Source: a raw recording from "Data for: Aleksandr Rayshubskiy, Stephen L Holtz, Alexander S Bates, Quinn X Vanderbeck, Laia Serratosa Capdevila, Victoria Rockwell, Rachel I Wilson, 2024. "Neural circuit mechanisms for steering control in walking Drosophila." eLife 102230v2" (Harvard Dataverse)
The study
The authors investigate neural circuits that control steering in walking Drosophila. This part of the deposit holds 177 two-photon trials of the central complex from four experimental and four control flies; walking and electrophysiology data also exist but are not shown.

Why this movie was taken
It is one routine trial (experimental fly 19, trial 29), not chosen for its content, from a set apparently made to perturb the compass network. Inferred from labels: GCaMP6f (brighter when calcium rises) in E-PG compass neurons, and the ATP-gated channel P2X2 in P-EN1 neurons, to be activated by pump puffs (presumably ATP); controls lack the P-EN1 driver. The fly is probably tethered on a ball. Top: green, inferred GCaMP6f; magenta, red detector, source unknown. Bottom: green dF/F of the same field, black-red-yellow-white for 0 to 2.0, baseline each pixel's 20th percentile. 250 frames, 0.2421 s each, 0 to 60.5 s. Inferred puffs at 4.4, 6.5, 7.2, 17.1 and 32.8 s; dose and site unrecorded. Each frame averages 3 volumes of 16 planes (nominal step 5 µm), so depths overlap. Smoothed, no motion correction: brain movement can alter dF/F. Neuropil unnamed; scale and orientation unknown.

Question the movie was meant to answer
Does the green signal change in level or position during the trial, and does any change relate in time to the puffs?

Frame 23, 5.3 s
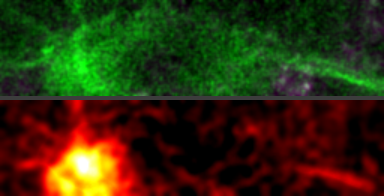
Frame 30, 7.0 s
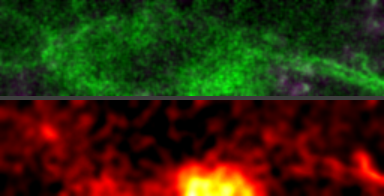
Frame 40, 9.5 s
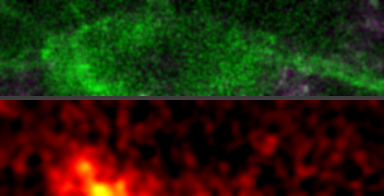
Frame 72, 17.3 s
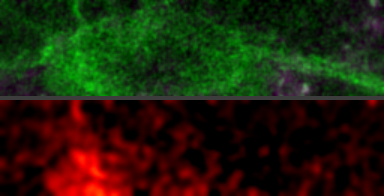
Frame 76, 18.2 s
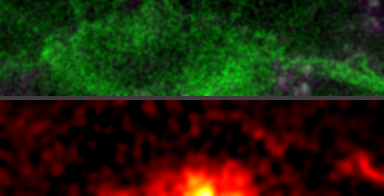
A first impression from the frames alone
Puff-linked shifts may be one-way rotations that continue after arrival, rather than jumps to a fixed site. Seen: after the first puff the bump ends slightly farther down the old limb. At 17.3 s the old bump is diffuse and slightly lower. After the 17.1 and 32.8 s puffs, activity enters at the lower edge of the tract side and then climbs that limb (18.2 to 19.0 s, and 33.3 to 36.2 s). These steps share one sense around the ring: down the old limb, under, then up the tract side. Known: unilateral P-EN drive should push E-PG activity in one direction. Inference: the sweep passes through the unseen lower ring, and the fixed landing site partly reflects similar starting positions and the cropped view. Against: the 7.2 s puff was followed by spread back toward the old limb, and the bump was already sliding in this sense before any puff. The alternative is a seeded site, followed by relaxation to a neighbouring stable position.

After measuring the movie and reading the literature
Puffs bring compass activity to one place
In 18 of 19 puffs in two flies the compass activity ended at about the same place on the ring for each fly, which fits a reset better than a steady one-way push, but the path it took to get there could not be settled.

A one-way push should carry the compass bump a constant distance from any start. A reset should bring it to one place. The decisive test, bright bumps starting on both sides of the site with the whole ring in view, could not be made here. Fly 19's lower ring is cropped, its starts are alike, and the authors timed puffs to get large jumps.

The reader's local descriptions mostly hold. After the 17.1 s puff the left bump fades, the lower centre lights before the right limb, and activity climbs that limb. After 32.8 s it appears on the right limb, sinks slightly for a second, then climbs. But the bump slowed after the first puff, from 33 to 14 deg/s, and before 32.8 s there was almost no bump.

What is seen is a common destination: 18 of 19 puff events in two flies, at 291-308 degrees in fly 19 and 315-343 in fly 17. In fly 17 the starts were scattered (R 0.56 and 0.30) and the landings were not (0.99 and 1.00), which a constant push would not give. Landing beat random times in three movies but not in this one (p=0.11). Amplitude beat random times in all four.

Several measurements speak the other way. Control fly 01 also showed tight landing (p=0.0115), with relocation in 5 of 9 puffs, though its peaks came at 1.5-1.8 s and amplitude was p=0.06. Local tracks in fly 19 never show a net rise in phase: 5 of 9 move clearly in the reader's sense and 4 barely move. Cropping hides the other direction, and some of those responses later return to the left. In fly 17 the sense is mixed, 6 of 9 opposite to the reader's. Of eight fly 17 events inspected, seven rise without a leading sector, but most had only a dim bump beforehand; the two bright starts split one and one. One fly 19 event looks like a true sweep.

Each frame averages three volumes and overlaps 16 depths. A transit quicker than 0.24 s would look like a jump, and fly 19's exact landing phase may be set by the field edge. Projection cannot easily explain the destination in fly 17, where more of the ring is visible.

The best reading is a fixed target per fly, about 85%; seeding in place is likely but unproven, about 60%. Drive from P-EN1 and later turning are inferred. The paper already states that the bump 'tended to jump to the same location in every trial', with jumps of both signs. Only the route remains new, and it is unsettled.

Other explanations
1. One-way push with continuation, about 12%. For: lower-centre lead at 6.5 and 17.1 s; local tracks after landing in fly 19 show 5 of 9 clear decreases (main 17.1, 32.8; t14 21.5, 30.1, 51.4), 4 of 9 within about 10 deg, and no net increase. Against: crop censors movement down out of the field, and vector averages show returns toward the left in fly 19 (main 6.5; t14 11.1 and 42.6). In fly 17, 6 of 9 tracks end net increased and 3 net decreased, with reversals. Start spread collapses at landing. A push of variable size that stops at a fixed site is not excluded.
2. Near starts flow, far starts jump (a refinement of the best explanation), about 40% as a detail. For: sweep-like 7.7 s case from a near start; modelled switch near 90 deg. Against: 31.9 s also started near (-85) yet rises in place; 4.0 s was far (134) yet looks swept.
3. Crop or visibility creates the common site, about 10%. For: fly 19 edge; control peaks cluster near 330 with p=0.0115. Against: fly 17 shows more of the ring; experimental onsets +0.25 to +0.84 s, whereas the five control relocations peak at +1.5 to +1.8 s.
4. Brain motion, about 1%.
Rivals 2 and 3 can overlap with the best explanation, so figures do not sum to 100.

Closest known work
Nearest: PMC12279373 (opened), same dataset. Same: fixed landing site, jumps of both signs, later turns. Left as new: only the route to the site and the sense of movement after landing, neither settled here.
PMC9286743 (opened): model reproducing Kim et al. 2017; smooth shift for near stimulation, jump for far, switching near 90 deg. Differs: direct stimulation of heading cells, in a model.
PMC5440168 (opened): P-EN to E-PG anatomical offset, the basis of the push idea; no local ATP jump in the passages read.
PMC10881397 (opened): P2X2 in PFL2 cells. PMC10881393 (opened): no P2X2 passage found.
Green et al. 2017 and 2019, cited by the source: the ids tried were not open, so not tested.

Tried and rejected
Main-movie landing with all five logged puffs: R 0.62, p=0.11; leaving out 4.4 s and merging 6.5/7.2 (R near 1) is post hoc. Global vector-average drift was replaced by local tracking because it jumps between coexisting patches; local tracking in turn misses movement into the cropped bottom. fly19 t11 could not serve as a no-puff control. fly04 and fly23 not opened (limit of five). My first report said the reader's refutation test was largely met; it was not, and this is withdrawn.

